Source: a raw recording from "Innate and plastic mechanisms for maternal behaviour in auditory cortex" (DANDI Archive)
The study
Isolated mouse pups emit ultrasonic distress calls, and virgin females can learn to retrieve them while co-housed with a mother and litter. The authors imaged excitatory or inhibitory neurons in female auditory cortex while playing tones, pup calls and calls morphed in tempo, to ask how much call sensitivity is innate and how experience and oxytocin shape it.

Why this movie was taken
Mouse NV37 (C57BL/6), a virgin co-housed and tested for retrieval every 12 h, was imaged at baseline, first retrieval and 24 h later; this is the first-retrieval stage. Two-photon imaging in vivo, one grey panel: excitatory neurons carry a calcium indicator (type not recorded) and brighten as calcium rises with firing. Pup calls with changed inter-syllable intervals were played, but sound times are not stored, so changes cannot be matched to sounds. The clip is raw frames 535-768 of 820, 232 frames at about 3.9 per second, 0-59.14 s. A 3-frame running mean (0.8 s) and slight spatial smoothing blur brief events; contrast is fixed. Motion and bleaching are uncorrected, so shifts of the picture can mimic brightness changes. Scale and orientation are unknown.

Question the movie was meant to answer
Which excitatory neurons, if any, change in brightness during playback of tempo-morphed calls at this stage, and how?

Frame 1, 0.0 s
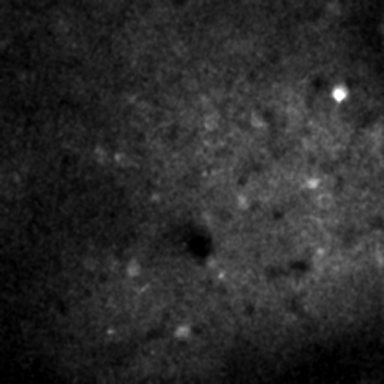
This is a patch of auditory cortex in a living virgin female at the stage when she first retrieves pups. Its excitatory neurons receive sound-driven input from the thalamus and from neighbouring cortex, and local inhibition limits how long and how strongly they fire. Spikes open voltage-gated calcium channels, so indicator fluorescence reports firing indirectly, with a rise and slow decay that outlast the spikes. Pup calls are rhythmic trains of syllables; stretching or compressing the gaps tests whether these cells accept only the natural tempo or a broader range, a tuning that experience and oxytocin may widen.

At the start most of the population appears to be at low calcium: a few somata stand slightly above a diffuse haze of labelled dendrites and axons. One neuron shows a rim of indicator around a darker centre, as expected when the indicator stays out of the nucleus. Its compact neighbour is brighter, and one isolated body is saturated. A single frame cannot say whether these are firing or simply hold more indicator; the saturated one may be overfilled or unhealthy, and further rises in it would be hidden. The large dark gap is probably a blood vessel, and smaller ones may be vessels or unlabelled cells.

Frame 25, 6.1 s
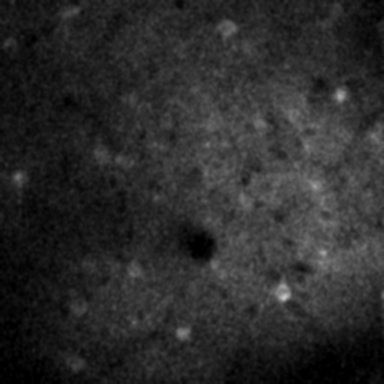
Activity in this patch looks sparse and staggered, with different excitatory neurons raising calcium at different moments rather than the population firing together. The body that began saturated dims steadily over the six seconds until it no longer saturates. This weakens my earlier suggestion that it is overfilled or unhealthy: it was probably at the top of a large transient, with calcium being pumped out and indicator releasing its calcium after a burst. The compact bright neuron fades more modestly.

Meanwhile a soma beyond the smaller dark gaps, faint at about 4 s, is bright by 6.1 s, consistent with new firing. One neuron at the far left edge and another near the top brighten from about 5 s.

The tissue also shifts slightly and several faint somata emerge together, so a change in focal depth could explain part of both the losses and gains. Whether calls drove any of these cells cannot be told without sound times.

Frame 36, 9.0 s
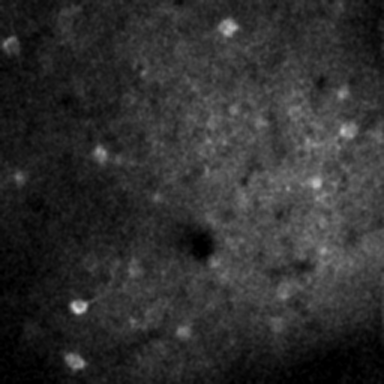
Activity passes from one set of excitatory neurons to another, and by 9.0 s several widely spaced cells are elevated together. The soma beside the smaller gaps stays bright until about 7.2 s, then largely fades within half a second. The nearby dark gap changes outline as it does so, so a focus shift probably adds to calcium clearance, and I am less sure that its earlier rise was pure firing.

A neuron near the lower left jumps up by 6.7 s and slowly declines after about 8 s, as a transient would after a burst. Its neighbour surges later, between 7.9 and 9.0 s, showing a bright cytoplasmic rim and a thin process, probably a dendrite. Over that same second three more cells rise, at the upper left, mid-left and right, while the top neuron brightens again. The far-left neuron dims, which argues against a uniform brightness change. Shared input, possibly a call, could recruit this scattered group, but motion or coincidence remains possible.

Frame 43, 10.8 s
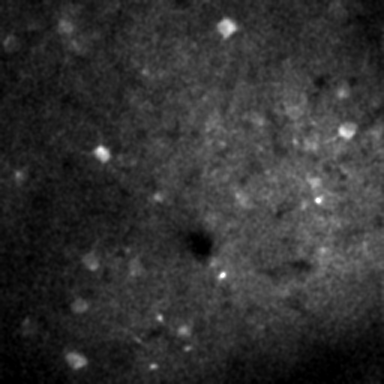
The scattered group from 9.0 s now splits, with each excitatory neuron following its own calcium course. The mid-left neuron climbs to saturation by 9.5-10.2 s and stays high. The right-hand neuron also brightens, and a process, probably a dendrite, lights up with it at 9.2-9.7 s, then fades while the soma remains bright, perhaps because calcium clears faster from a thin branch. The rimmed neuron at lower left loses a little over a third of its signal by 9.7 s and about half by 10.2 s, its process fading too, while the cell below it stays elevated. Between 9.7 and 10.2 s another soma just above them appears with a rim and a process, then dims slightly.

Small bright points also emerge, first beside the large vessel-like gap, then on the right and among the lower cells by 10.8 s. They are much smaller than somata, so they are probably dendrites cut across, some perhaps from deeper active neurons. Because several appear together, a focus shift could contribute.

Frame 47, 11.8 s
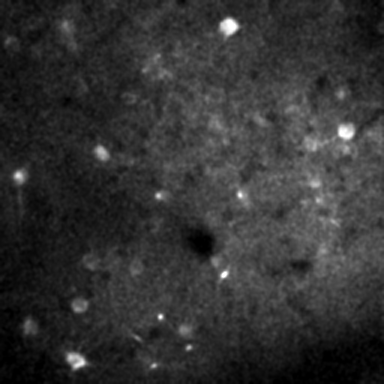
The excitatory neurons keep diverging. The far-left neuron brightens progressively, and by 11.5 s a thin process, probably a dendrite, shows beneath it. Soma and process appearing together fit renewed firing, with calcium entering both, although a tilt of the focal plane could also reveal the process. The top, right-hand and lowest-left neurons also brighten, the last with a stronger rim around a dark nucleus, while the mid-left neuron falls from near saturation, as expected if its burst has ended and calcium is being cleared. These opposite changes argue against bleaching or a uniform brightness shift.

The right-hand neuron's process is visible again throughout, so my idea that a thin branch simply clears calcium faster is weakened; focus may explain its earlier disappearance.

The small point on the right fades mainly between 11.0 and 11.5 s, while one near the centre sharpens, trailing a dim tail, and the vessel-side point becomes elongated. That supports obliquely cut dendrites, but their brightness may follow depth as much as calcium.

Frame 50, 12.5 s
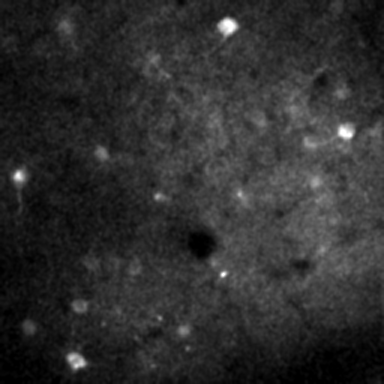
The active excitatory neurons largely keep their calcium while the optical section through the tissue probably changes depth. The top, right-hand, far-left and lowest-left somata stay bright, consistent with continued firing or with slow indicator decay after a burst. Meanwhile the small points among the lower cells fade together by 12.3-12.5 s, the central one dims and the vessel-side one shrinks.

Over the same interval a thin process emerges from the top neuron, the far-left neuron's process sharpens, and the right-hand neuron's process resolves into a curved branch. The large vessel-like gap also gains a crisper edge. Dendrites of separate cells appearing as other cut profiles vanish is better explained by a shift in focus than by coordinated calcium entry, so the far-left process, which I linked to renewed firing, is now weaker evidence for it.

The mid-left neuron keeps dimming gradually from its 9.7 s peak, still fitting calcium clearance, though depth may contribute.

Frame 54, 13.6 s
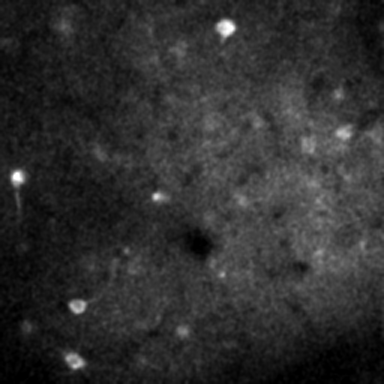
The excitatory neurons diverge again while the focal plane probably keeps moving, so only some of these changes are likely to be firing. The right-hand neuron dims steadily from 12.5 s, which fits calcium clearance after a burst, but its process vanishes and a round soma emerges beside it at the process's far end. So the far end of the "curved branch" I described was probably partly the edge of this second cell, now cut nearer its middle.

The mid-left neuron falls almost to background. Against this trend, a rimmed neuron just above the lowest-left cell brightens, mostly from 13.1 s, and a faint process, probably a dendrite, leads away from it by 13.6 s. The small body between the mid-left neuron and the large vessel also rises. Both could be newly firing, or coming into focus: the vessel edge blurs, the top neuron's process shortens to a stub, and the vessel-side point fades. The far-left soma and its process stay bright, consistent with sustained calcium.

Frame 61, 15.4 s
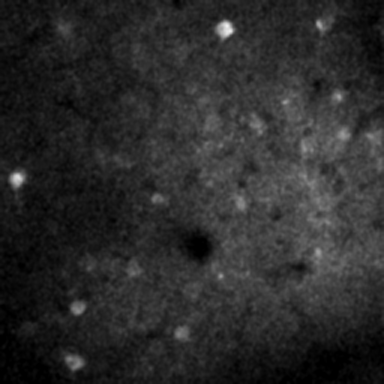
Most of the bright excitatory neurons lose signal together, probably through calcium clearance combined with a continuing change in the depth of the section. The rimmed lower-left neuron stays bright until about 14.1 s, then dims. Its process toward the vessel side fades by 14.3 s, while a faint process shows on its opposite side between 14.1 and 14.8 s and then fades too. Its dark nuclear centre also fills in, as if the section had moved from the middle of the soma toward its cap. This makes its earlier rise weaker evidence for new firing. The far-left neuron's process disappears before its soma dims modestly, which also fits a depth change.

The small body near the large vessel fades steadily, and the lowest-left and right-hand neurons decline as well, while the top neuron stays bright. Against this trend, a soma at the upper right appears at 15.1 s and brightens along one side by 15.4 s. It could be starting to fire, but coming into focus is equally plausible.

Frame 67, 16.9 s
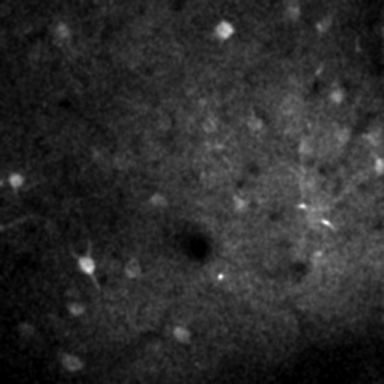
One lower-left excitatory neuron now shows the clearest calcium rise so far, probably from a burst of spikes. Its rimmed outline is already faintly visible at 15.6 s, then brightens severalfold by 16.1-16.4 s with little change in size and dims only slightly by 16.9 s. The averaging may hide a faster onset. Two thin processes on one side and a thicker one on the other, probably dendrites, brighten with the soma, as expected if calcium enters both compartments. The somata beside and below it do not rise, so firing explains this better than focus alone.

Over the same second, two short dendrite-like segments brighten on the right and the vessel-side point intensifies. Shared input could link these events, but a long faint process also emerges at the far left and a neighbouring soma gains a clearer rim, so depth is probably still changing.

The far-left, lowest-left and upper-right neurons fade. The upper-right cell's brief appearance is therefore weak evidence of sustained firing.

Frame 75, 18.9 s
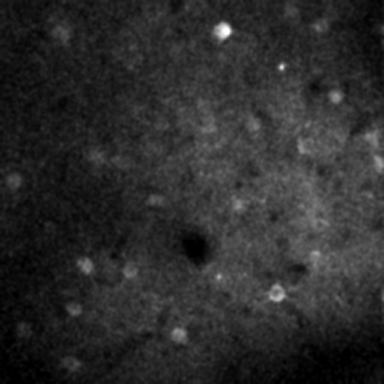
The earlier lower-left burst subsides as two other excitatory neurons rise, but a shift in tissue depth probably accounts for much of the loss. Between 17.2 and 17.7 s the lower-left neuron loses its dendrites and dims, while the two short segments on the right, the long far-left process and the far-left soma fade too. Such an abrupt loss from unrelated cells is hard to explain by calcium clearance alone, so the lower-left neuron's sharp rise, which I credited mainly to firing, probably included a focus contribution.

The top neuron instead brightens from about 18.2 s until part of it saturates, consistent with renewed firing. A neuron beside the smaller vessel-like gap, not distinguishable at 18.2 s, shows a faint rim by 18.7 s and a bright cytoplasmic ring around a dark nucleus by 18.9 s. Its neighbours change little, which favours new calcium entry, though a bright point, probably a cut dendrite, emerges near the upper right at the same time, so depth may contribute.

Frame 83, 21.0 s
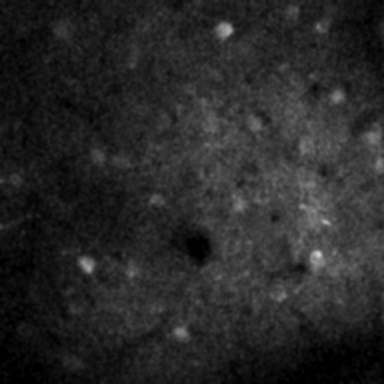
The excitatory neurons trade calcium again, and in the ringed neuron the fall looks like ordinary clearance. The neuron beside the smaller vessel-like gap, at the same place as the soma that brightened near 6 s, peaks at 19.5 s, loses half its signal in about a second and nearly disappears by 21.0 s. It keeps its ring around a dark nucleus while it fades, as expected when calcium is pumped out of a cell still in the section. Its neighbour across the gap brightens mostly between 20.5 and 21.2 s, either firing or entering focus.

The two short dendrite-like segments on the right reappear and peak near 20.5 s, and the long far-left process returns at about the same time. This pairing was last seen around 16.9 s. The section may have revisited an earlier depth, but the surrounding neuropil resembles its pattern at 16.9 s no more than the neuropil in between does, so renewed calcium in the same processes is at least as likely.

The outermost lower-left neuron, the one that burst near 16 s, brightens again from 19.2 to 20.2 s with a short process, probably a dendrite; the process then fades while the soma stays bright. The top neuron declines gradually from saturation, as expected for calcium clearance after a burst.

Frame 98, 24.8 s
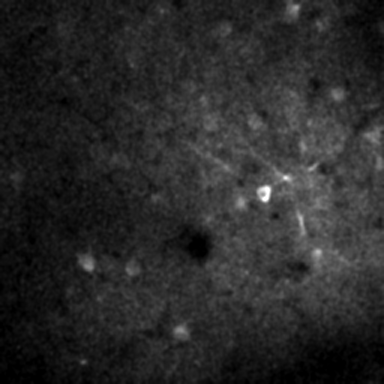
One central excitatory neuron, beside the small dark gaps, now gives the strongest evidence for burst firing so far. It is barely distinguishable from the haze at 24.1 s, yet its cytoplasm is bright by 24.3 s and saturates around a darker nucleus by 24.6-24.8 s. The neighbouring soma and small gaps barely change, so a focus shift alone is a poor explanation. A bright point nearby, a thin process running through it and several other segments, probably dendrites, light up about a quarter to half a second after the soma. The segments point toward a spot beside the bursting cell where no soma is in focus, so they probably belong mostly to a second neuron lying outside the section, perhaps driven by the same input.

Before this, the population was quietening. The top neuron declines to near background by 23.6 s, continuing its probable calcium clearance, and the outermost lower-left neuron dims more slowly. The right-hand segments fade together between 22.3 and 23.0 s without a clear change in the surrounding neuropil, so calcium leaving thin branches is at least as likely as a depth change. A neuron at the upper-right edge brightens by 24.1-24.8 s, perhaps through shared input, though it starts earlier.

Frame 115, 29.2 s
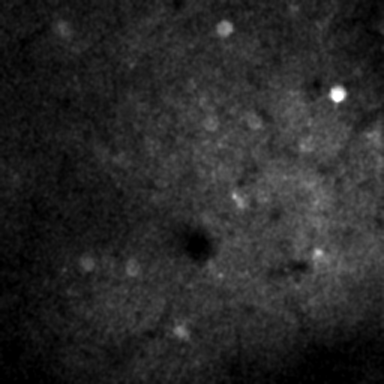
The central neuron's burst ends and its calcium is probably being cleared, while other excitatory neurons rise in sequence. Its soma falls from saturation to a weak ring by 26.4 s and nearly merges with the haze by 27.6 s. Keeping the ring shape as it fades fits pumping and slow indicator decay better than simple loss of focus. The nearby bright point and the dendrite-like segment below it peak at 25.1-25.3 s, when the soma has already begun to dim, and fade by about 27.1 s. This later, shared course strengthens the view that they belong to another neuron outside the section and did not fill from this soma.

The compact neuron beside the elongated dark gap briefly saturates near 26 s, the top neuron brightens by 27.1 s and then slowly declines, and the upper-right neuron climbs mainly after 27.6 s to saturation. These staggered, isolated rises with little change in the large vessel favour separate firing over one common focus shift. Any link to calls is unknown.

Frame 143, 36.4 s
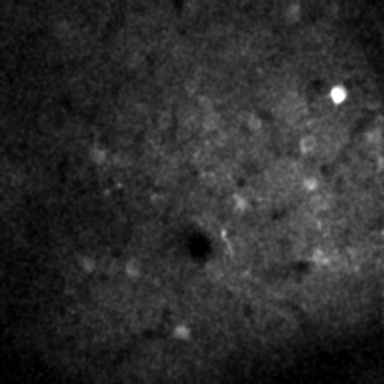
A neuron right of centre now gives the clearest burst-like response of the movie, because its dendrites can be traced directly to its soma. It occupies the same place as the compact bright neuron of the opening seconds. It cannot be told from the haze at 30.5 s, yet by 31.5 s its soma saturates with several branches radiating from it, as expected if spikes spread back into the dendrites and open calcium channels there. Neighbouring somata and the neuropil barely change, so focus alone is a poor explanation. The branches lose half their signal in about a second and reach the haze by about 34.5 s. Saturation hides the soma's early fall, but once unsaturated it still takes about two seconds to halve, and it is left alone and dimming by 35.1-36.4 s. This revives the idea that thin branches clear calcium faster, having more membrane per volume.

A neuron at the right edge rises separately near 33.5 s. The top neuron fades by 31.5 s. The upper-right neuron declines until 35.6 s, then saturates again by 36.4 s, probably a second burst. A short dendrite-like segment appears beside the large vessel, perhaps from firing or a depth shift.

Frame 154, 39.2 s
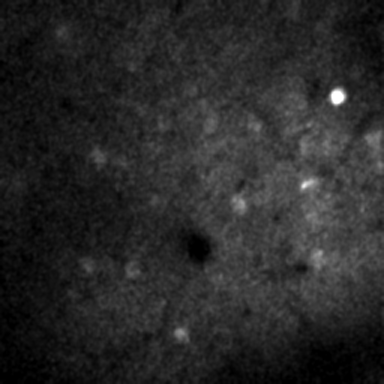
The upper-right neuron holds high calcium while most of the other somata stay quiet. It remains saturated from 36.4 to 39.2 s, which suggests continued or repeated firing, although slow indicator decay from a very high peak could also hold it there and saturation hides any fall. Its persistence while finer structures change around it makes a brief passage through focus unlikely. The mid-left neuron also rises, peaking near 36.9 s and halving over the next two seconds, a smaller transient than its earlier one.

Brief calcium in thin processes now looks likelier than depth for most of the finer changes, because the surrounding neuropil keeps its pattern while they come and go. The segment beside the large vessel fades by 37.4 s. The two short segments on the right seen near 16 and 20 s brighten together again at 37.9-38.1 s and are fading by 38.7 s, so they may be parts of one dendrite that is active repeatedly.

By 38.7 s a streak brightens across the soma of the right-of-centre neuron that burst near 31.5 s, then weakens. It is narrower than the soma and slants differently from that cell's branches, so it is probably another dendrite, either active or newly in focus, and not a somatic burst.

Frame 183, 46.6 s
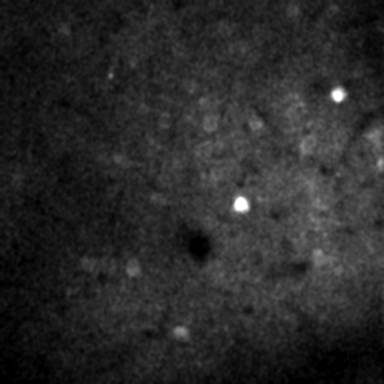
The compact excitatory neuron beside the small central gap now fires what is probably a strong burst, after staying at a modest, steady level until now. Its soma is unchanged at 44.0 s, saturates by 44.5 s and is only slightly smaller at 46.6 s. Its shape was already in focus and its neighbours barely change, so calcium entry explains this better than depth. No dendrites light up with it; they may lie outside the section.

The upper-right neuron shrinks gradually until 45.8 s, favouring slow clearance from a high peak over the continued firing I suggested, then recovers nearly all its signal by 46.6 s, probably through new spikes. A cell at the right edge brightens from 43.3 s and peaks at 44.0 s, about half a second before the compact neuron, so the two overlap but do not rise together.

Several short segments beside the lowest soma appear from 39.7 to 40.5 s, just after a brief sideways shift of the tissue, and mostly vanish by 41.7 s, while that soma changes little. The top neuron makes a small rise at 40.7 s and the two right-hand segments brighten again near 41.5 s. With the neuropil pattern otherwise preserved, these are probably active dendrites, though the shift leaves depth possible for the first group.

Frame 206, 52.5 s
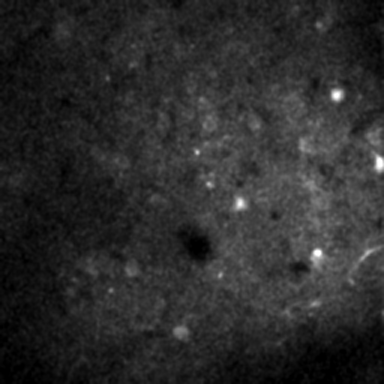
Two more excitatory neurons fire probable bursts in turn while the earlier ones clear calcium. The soma beside the elongated dark gap, the same cell that saturated near 26 s, is modest until 48.6 s, saturates from 49.2 s and peaks at 49.7 s with faint processes leading from it. Over the next one to three seconds it shrinks back to a saturated compact core with a dimmer body beneath, and the core may be a slower-clearing part of the cell or a second structure overlapping it.

The right-edge neuron rises later, between 50.4 and 51.5 s, with a tapering process that fits calcium entering a dendrite. Neighbouring somata barely change, favouring firing over focus. The upper-right neuron completes its new rise by 47.1 s, holds it until about 49 s and then fades, which fits another burst followed by clearance. The central neuron fades after 47.6 s, with a partial recovery near 49.4 s.

By 52.5 s, a curved process, short segments at the lower right and two central points appear together without a traceable soma; shared input or a depth shift could explain them.

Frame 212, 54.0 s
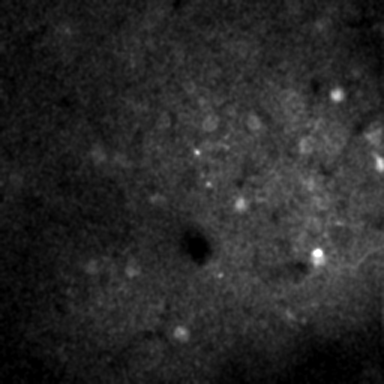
The neuron beside the elongated dark gap regains calcium soon after its last burst, probably through a smaller second round of firing. The dimmer body beneath its compact core strengthens from 52.7 s to about 53.3-53.5 s, then eases slightly. The core looks larger over the same period, which makes one cell somewhat more likely than the two overlapping structures I suggested, although saturation hides its real course.

The central neuron keeps fading, the upper-right neuron dims slightly and the right-edge neuron loses about a quarter of its signal, all consistent with calcium clearance.

The short segments at the lower right join into a forked process, probably a dendrite, that peaks near 53.0 s and nearly vanishes by 54.0 s. The curved process is already fading by then and ends as a faint line. The neuropil around them keeps its pattern before, during and after, which makes a depth shift less likely and favours brief calcium in dendrites whose somata lie outside the section. Their near-coincidence would fit shared input, but a small focus change cannot be excluded.

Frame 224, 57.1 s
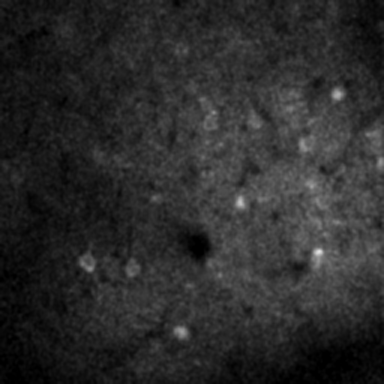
The excitatory neurons that fired earlier are mostly clearing calcium, and one lower-left neuron brightens at the end. The right-edge neuron falls steadily throughout, to about a third of its level at 54.0 s, as expected once a burst ends, although lateral movement could push part of it out of view. The neuron beside the elongated dark gap also declines, its compact core and dimmer body both weak by 57.1 s, and the upper-right neuron dims slightly.

The lower-left neuron, in the same place as the cell that burst near 16 s, is barely visible at 56.6 s, then shows a bright cytoplasmic rim around a dark nucleus, with a short thin process, by 57.1 s. New firing could do this, but the soma beside it also changes from a diffuse body to a clearer ring without brightening much, so depth probably contributes.

The central neuron blurs and shifts slightly near 55.6 s, then sharpens and brightens, so tissue motion is likelier than a second burst. The two central points vanish by 55.0 s with no matching somatic change, either as calcium clears from them or as cut processes leave focus.

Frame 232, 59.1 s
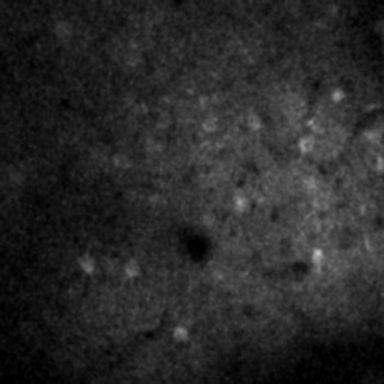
The patch ends without a clear new burst: its recently active excitatory neurons are mostly clearing calcium while the section again changes depth. The lower-left neuron stays bright until about 57.9 s, then dims and loses its process. Its dark nuclear centre and that of the soma beside it fill in together by 58.4-59.1 s, as if both are now cut nearer their caps. That strengthens the depth explanation for its rise at 57.1 s. The central neuron dims and broadens from 57.9 s, so defocus probably adds to clearance, and the upper-right neuron fades modestly.

On the right, a soma instead resolves into a ring around a dark nucleus by 58.9 s, with a small body beside it and short dendrite-like segments near the edge. Nearby dark gaps sharpen too, favouring focus over firing.

Across the clip, the convincing responses are isolated, staggered bursts in a few neurons; whether altered call tempo drove them remains undetermined without sound times.

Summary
Excitatory neurons in auditory cortex combine thalamic and cortical input, while inhibition limits their firing. Spikes admit calcium, so the indicator rises quickly and decays slowly as calcium is cleared. In this patch, probable bursts were sparse and staggered, and most cells stayed near the haze. That fits recordings from awake rats, where a sound strongly drives fewer than 5% of auditory cortical neurons at any instant [PMC2214813]. The body saturated at 0 s is the upper-right neuron, which dimmed by 6.1 s, saturated again from about 28.7 to 33.8 s and stayed at least partly saturated from 35.8 to about 52.5 s, with new rises near 36 and 46.5 s. Other strong rises came from a central neuron (24.3-24.8 s), a right-of-centre neuron with attached dendrites (31.5 s), a compact central neuron (44.5 s), a neuron beside the elongated gap (about 26 and again 49.2 s) and one at the right edge (smaller rises near 17, 33.5 and 44 s, strongest at 51.5 s). Around 6-15 s several bright somata appeared while the tissue shifted sideways and the neuropil pattern changed. That group probably mixes firing with a different depth. By 59.1 s the patch was mostly quiet.

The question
Partly answered: the movie shows which neurons brightened, but not whether altered call tempo caused it. A minority did so, mostly one at a time. In the clearest cases cells rose to saturation in about half a second, close to the limit set by the frame averaging, and then decayed over seconds. The best evidence is at 24.3, 31.5, 44.5 and 49.2 s, where single somata rose while their neighbours and neuropil changed little; the upper-right neuron shows prolonged, renewed elevation. The 9-13 s group and the lower-left rises near 16 and 57 s are less certain because the tissue moved. In a recording of the same patch with pure tones, the upper-right, right-of-centre, compact central and lower-left neurons also brightened strongly, so their activity is not special to tempo-morphed calls. Without sound times, spontaneous firing cannot be separated from call responses, and one stage cannot show an effect of experience.

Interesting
1. The upper-right neuron reached saturation repeatedly, and never fell to the haze. It is also bright in two other recordings of this patch, one with calls and one with tones. It may be unusually excitable, driven by many sounds, or rich in indicator. I am confident that one cell recurs, but not of the cause. Aligning trials to sound onsets, lowering detector gain and targeted electrical recording would separate these.

2. The right-of-centre neuron's branches halved in about a second and were gone by about 34.5 s, while its soma, once out of saturation, took about two seconds to halve. Faster clearance in thin dendrites could explain this; weak signal and the clipped somatic peak also contribute. Confidence is low to moderate; fast, unsaturated imaging of soma and branch with a calcium-independent structural label would test it.

3. The brain probably moved in depth around 6-18 s, and in other work locomotion commonly shifts mouse cortex by up to about 5 µm [PMC7318612]. The top, right-hand and two lowest-left neurons of that period barely show in the other two recordings, as if they lie just off the usual section, though they may simply have been silent there. Later, short processes brightened with no clear neuropil change, and one pair on the right recurred near 16, 20, 38 and 41 s, so repeated dendritic calcium is likelier there. I am fairly confident of the early shift, less so of the dendritic reading, and am guessing that movement or arousal caused the shift. Volumetric imaging with a structural label, plus body and pupil video, could test both.

